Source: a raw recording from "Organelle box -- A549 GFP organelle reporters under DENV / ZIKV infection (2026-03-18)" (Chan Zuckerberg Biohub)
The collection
Live A549 human lung adenocarcinoma cells, each well carrying one GFP-tagged organelle marker, were filmed with dengue virus, with Zika virus or uninfected, to build a time-course record of organelles and cell shape. With this marker there are 9 dengue fields (well C1), 9 Zika fields (D1) and 18 uninfected fields (A1, B1). Fields of one well may overlap and are not independent replicates.
This movie: one field of dengue well C1. Left: GFP-tagged MAP4, a microtubule marker, as a maximum projection that may not span the whole cell depth; gamma 0.7, fixed contrast, and the brightest parts can saturate. Right: label-free phase, a single plane, reconstructed from brightfield. Spinning-disk confocal, 0.353 µm per pixel. There are only 4 frames, at 0, 6, 12 and 18 h after the first; filming began a few hours after virus was added, and the dose is not given. No channel reports which cells are infected. Cells can move, divide or detach unseen between frames. Bleaching, drift and focus are not corrected. Nobody chose this field for what it shows, so it may be uneventful.

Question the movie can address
Do the microtubule marker, cell shape and cell number change over 18 h in a dengue-exposed well, and does this differ from the uninfected and Zika wells?

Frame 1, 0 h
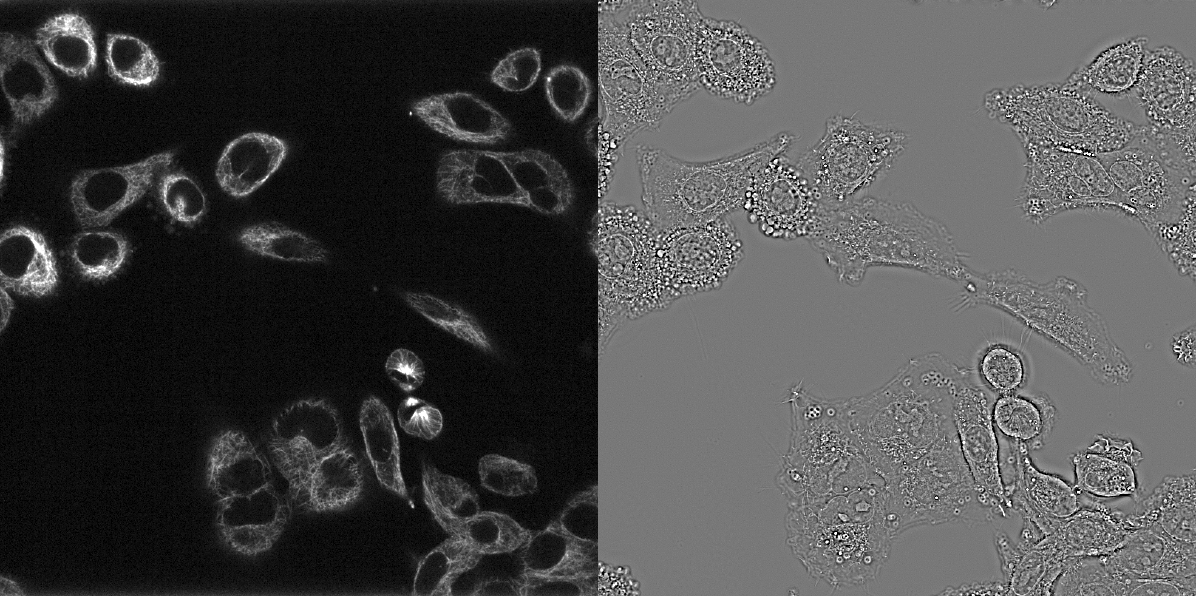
These A549 lung carcinoma cells carry GFP-tagged MAP4, which binds along microtubules and stabilises them, so its signal reports where polymer lies and how densely it is packed. In interphase, microtubules hold the ER and Golgi in place and serve as tracks for dynein and kinesin; in mitosis they are rebuilt into a spindle. Dengue enters by endocytosis and replicates on ER membranes near the nucleus. In other work flaviviruses can gather microtubules into cages around those sites (PMC10766649), but how far dengue needs the network is disputed (PMC4546964). The movie asks whether the network, cell shape or cell number changes over 18 h.

At this start, a few hours after virus addition, most cells are spread and in interphase, with fine MAP4-lined filaments surrounding MAP4-free nuclei, and together they cover about half the field. Some compact cells hold denser perinuclear bundles, and in a few, filaments cross or indent the nuclear area, probably along folds in the nucleus. The population is cycling: two adjoining round cells with fanned microtubules and bright spots where they meet are probably sisters finishing cytokinesis, the spots being bundled microtubules beside the midbody. Several cells are packed with refractile granules. Around at least one, the larger beads at the rim hold a faint MAP4 haze, so those are cytoplasm-filled blebs rather than lipid droplets or vacuoles; the inner granules remain unidentified. None of this identifies infection, since stress, cell-to-cell variation and marker expression could look alike.

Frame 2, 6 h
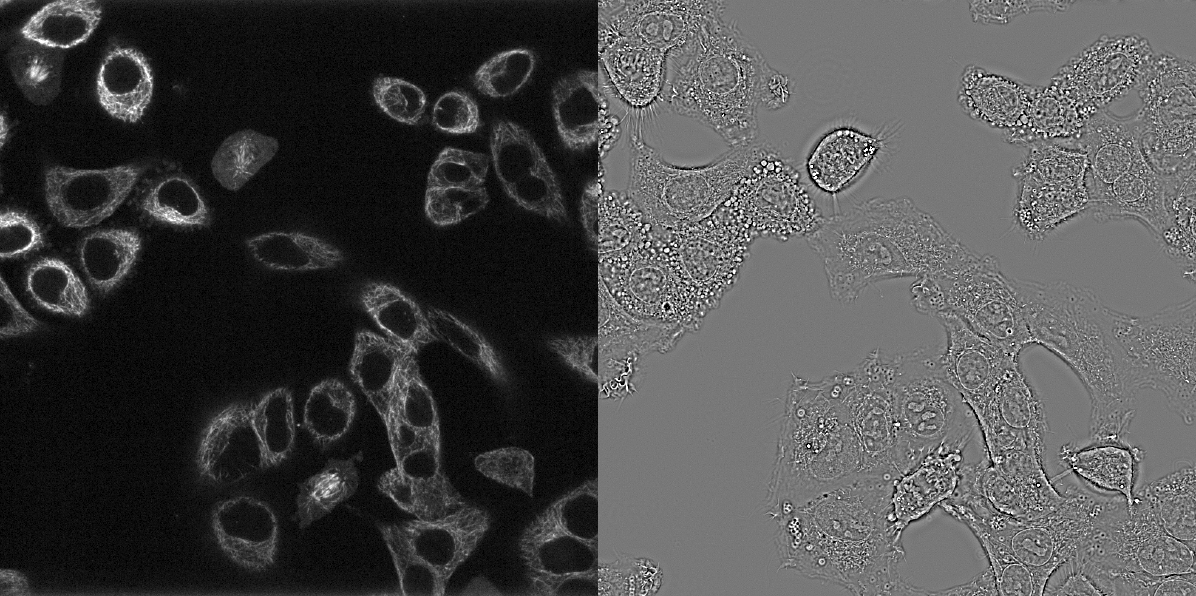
The cells are still cycling. Three have dissolved their interphase network and gathered microtubules into a central array, consistent with prometaphase or metaphase spindles, and a fourth, cut off by the field's edge, has drawn in and shows a similar diffuse MAP4 haze. The clearest, probably the same cell that was spread and in interphase in this spot at 0 h, has pulled in its edges, leaving thin retraction fibres. Its MAP4 haze now covers the former nuclear area, as expected after nuclear envelope breakdown. In other work, mitotic phosphorylation by CDK1 lowers MAP4's affinity for microtubules (PMC7479186), which would explain the haze around the spindle. That spindle lacks two clear poles, so it may be early, tilted or abnormal.

The paired round cells are gone, and flattened interphase cells occupy that area; the sisters probably finished dividing and respread, though six hours hides the sequence. Cells now cover about 64% of the field, up from 53%, as spread edges advance into open space. Granule-rich cells persist with dense perinuclear networks and beaded rims that again carry MAP4, and one has lost its nuclear indentation, so such folds can be temporary. No widespread network collapse or obvious cell loss is visible, which does not rule out infection.

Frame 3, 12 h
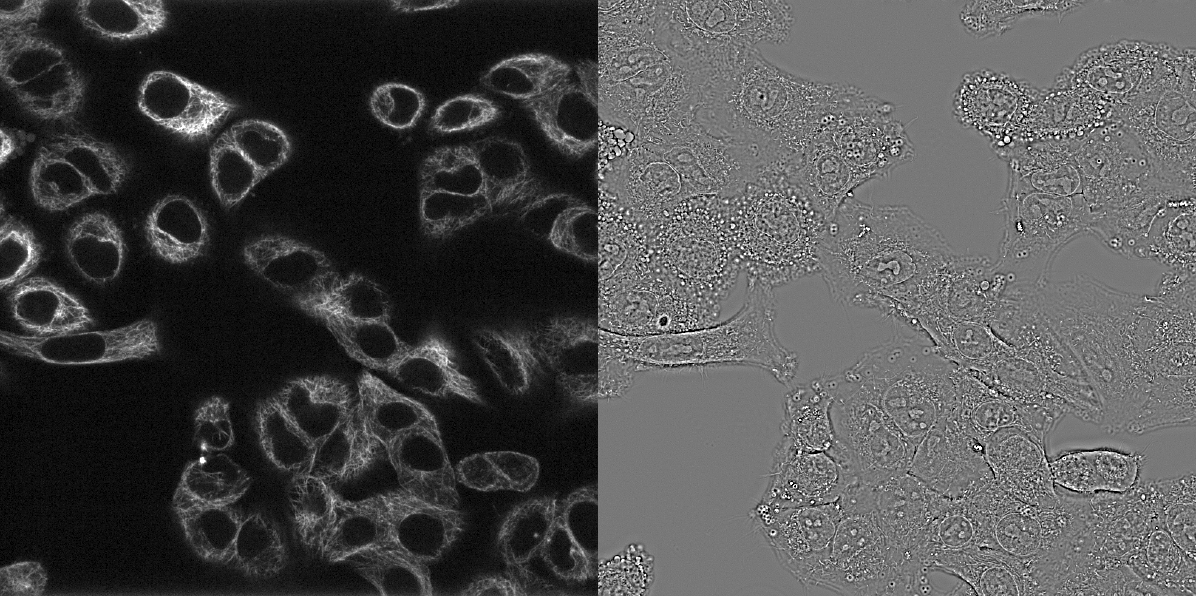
The cells are completing division and rebuilding interphase networks. Where the clearest mitotic cell stood at 6 h, two adjoining cells now each have a MAP4-free nucleus ringed by filaments, probably its daughters, so the doubtful spindle noted earlier was more likely early or tilted than persistently blocked. The mitotic site in the upper-left corner now holds two abutting nuclei with only a thin MAP4 line between them, so they are either very close sisters or share one cell. Just below, a smooth cell with one nucleus at 0 and 6 h has become two, a division that fell wholly between frames. Once CDK1 activity falls, MAP4 is expected to rebind polymer, which fits the loss of haze. In the lower colony, two intensely labelled spots facing each other across a narrow gap between cells, as in the 0 h pair, probably mark a bridge from a more recent division.

An elongated cell has extended into open space at one flank, its microtubules running along its long axis; this probably reflects migration, with aligned tracks supporting polarity. Cells now cover about 77% of the field, and more nuclei are visible, through division, migration or both.

Granule-rich cells persist. One at the margin shows the MAP4-containing rim blebs especially clearly, but such blebs have been present since 0 h, so they are a lasting feature of these cells rather than a new sign of dying. Networks otherwise remain filamentous, without widespread collapse, so any dengue effect is not evident here.

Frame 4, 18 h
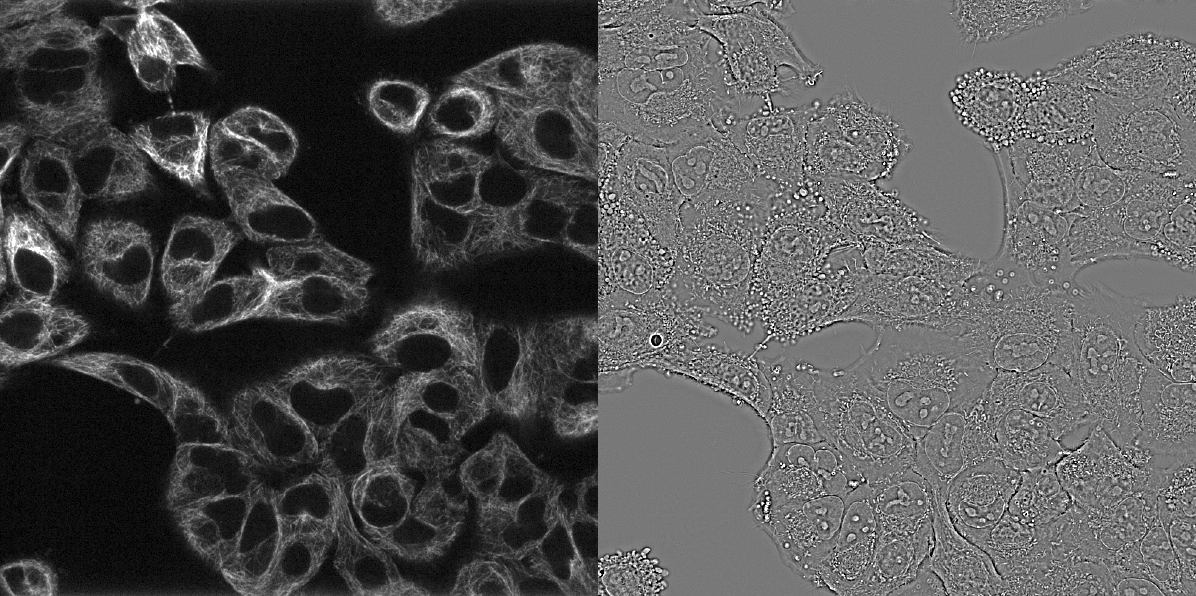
The cells keep spreading, their colonies have joined, and microtubules now fill more of each cell. The footprint grows only from about 77% to 81% of the field, but the densely labelled part of it rises from about 40% to 56%, as networks extend further into flattened cytoplasm. Focus and crowding may contribute; the typical brightness of labelled regions hardly changes, so this is wider rather than brighter labelling.

Near the top, two strongly labelled cells are joined by a thin, beaded MAP4 thread. They may be sisters on a late cytokinetic bridge. However, two similarly bright neighbours have stood in this area since 0 h, and more bright material now lies at the field's edge, so they could instead be those neighbours linked by a retraction fibre. The upper one has drawn in, with taut concave edges and fine fibres left behind. In the lower colony, the bright spots between cells have gone and both sides have flattened, as expected if abscission finished.

The elongated cell has probably bridged the gap to that colony: a curved cell with lengthwise microtubules now lines the gap's edge, its smooth arc suggesting tension shared between attached cells.

No clear spindle is visible. Granule-rich cells persist, and some rims still carry faint MAP4-filled beads, although the conspicuous blebs at the margin are gone, leaving that cell's fate open. Several nuclei are deeply indented by filament-rich cytoplasm, which in other work can accompany perinuclear viral factories but is not evidence of them by itself. Over 18 h, neither network collapse nor widespread loss appears.

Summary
These A549 cells repeatedly take down and rebuild their microtubules as they divide, spread and join neighbours. MAP4 lines the interphase filaments and reports that cycle. At 0 h most cells are in interphase in separate groups, and two round sisters are probably finishing cytokinesis. By 6 h those round cells are gone, and three others, probably four, have replaced their networks with a diffuse MAP4 haze, three with clear central arrays, as expected in mitosis. At 12 h nuclear pairs with rebuilt networks occupy at least two of those sites, so at least some of these divisions probably completed; another cell divided unseen between frames. At 18 h two strongly labelled cells are joined by a beaded thread, either a late bridge or a retraction fibre, while spread cells have merged much of the field into continuous colonies. Curved cells with lengthwise microtubules line a remaining gap. Granule-rich cells persist throughout. In other work dengue replicates on ER near the nucleus, but nothing here identifies infected cells.

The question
Cell number rises from roughly 35 to 55 visible nuclei (hand counts including cells cut by the edge), through division, entry into the field or both. The cells' footprint grows from 53% to 81% of the field, mostly before 12 h. The densely labelled share of that footprint rises from 35% to 56%, mostly after 12 h, at nearly constant brightness. No widespread network collapse or cell loss appears.

One field from each uninfected well behaves alike: nuclei rise about 1.6 to 1.7-fold (roughly 29 to 49 and 26 to 43), footprint from 46% to 65% and 43% to 60%, and labelled share from 44% to 60% and 34% to 47%. A second dengue field also spreads, from 66% to 84%. So growth and denser networks here need no dengue effect. Two Zika fields spread less (62% to 68% and 55% to 63%), stop gaining labelled share after 12 h, and hold more compact refractile cells at 18 h, with debris in one. These few fields, from single wells with unequal starting density, suggest a difference but cannot establish it. The lack of visible damage in dengue could mean little infection, early infection or subtle effects.

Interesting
1. Granule-rich cells sit beside smooth ones from 0 to 18 h. The larger beads at some rims contain MAP4, so they are cytoplasmic blebs, not lipid droplets; the inner granules could still include droplets, which dengue exploits and increases in BHK cells (PMC2760139). Similar cells occur in uninfected wells, so they are not specific to dengue. Membrane and lipid dyes with viral NS3 or dsRNA staining would test any link.

2. A cell near the upper-left corner has a mitotic array at 6 h, and the site holds two closely apposed nuclei at 12 h. At 18 h each has its own outline and nucleoli, with only a thin MAP4 line between, so a single folded nucleus is unlikely. It could be a binucleate cell after failed cytokinesis or very close sisters; similar pairs occur in an uninfected well. Filming every few minutes with DNA and membrane labels would separate these.

3. Microtubules run along the smooth edge of the gap at 18 h, which may reflect tension shared through cell junctions. The alignment is clear, but the tension is a guess. Actin imaging, laser cutting of the edge or myosin inhibition would test it.

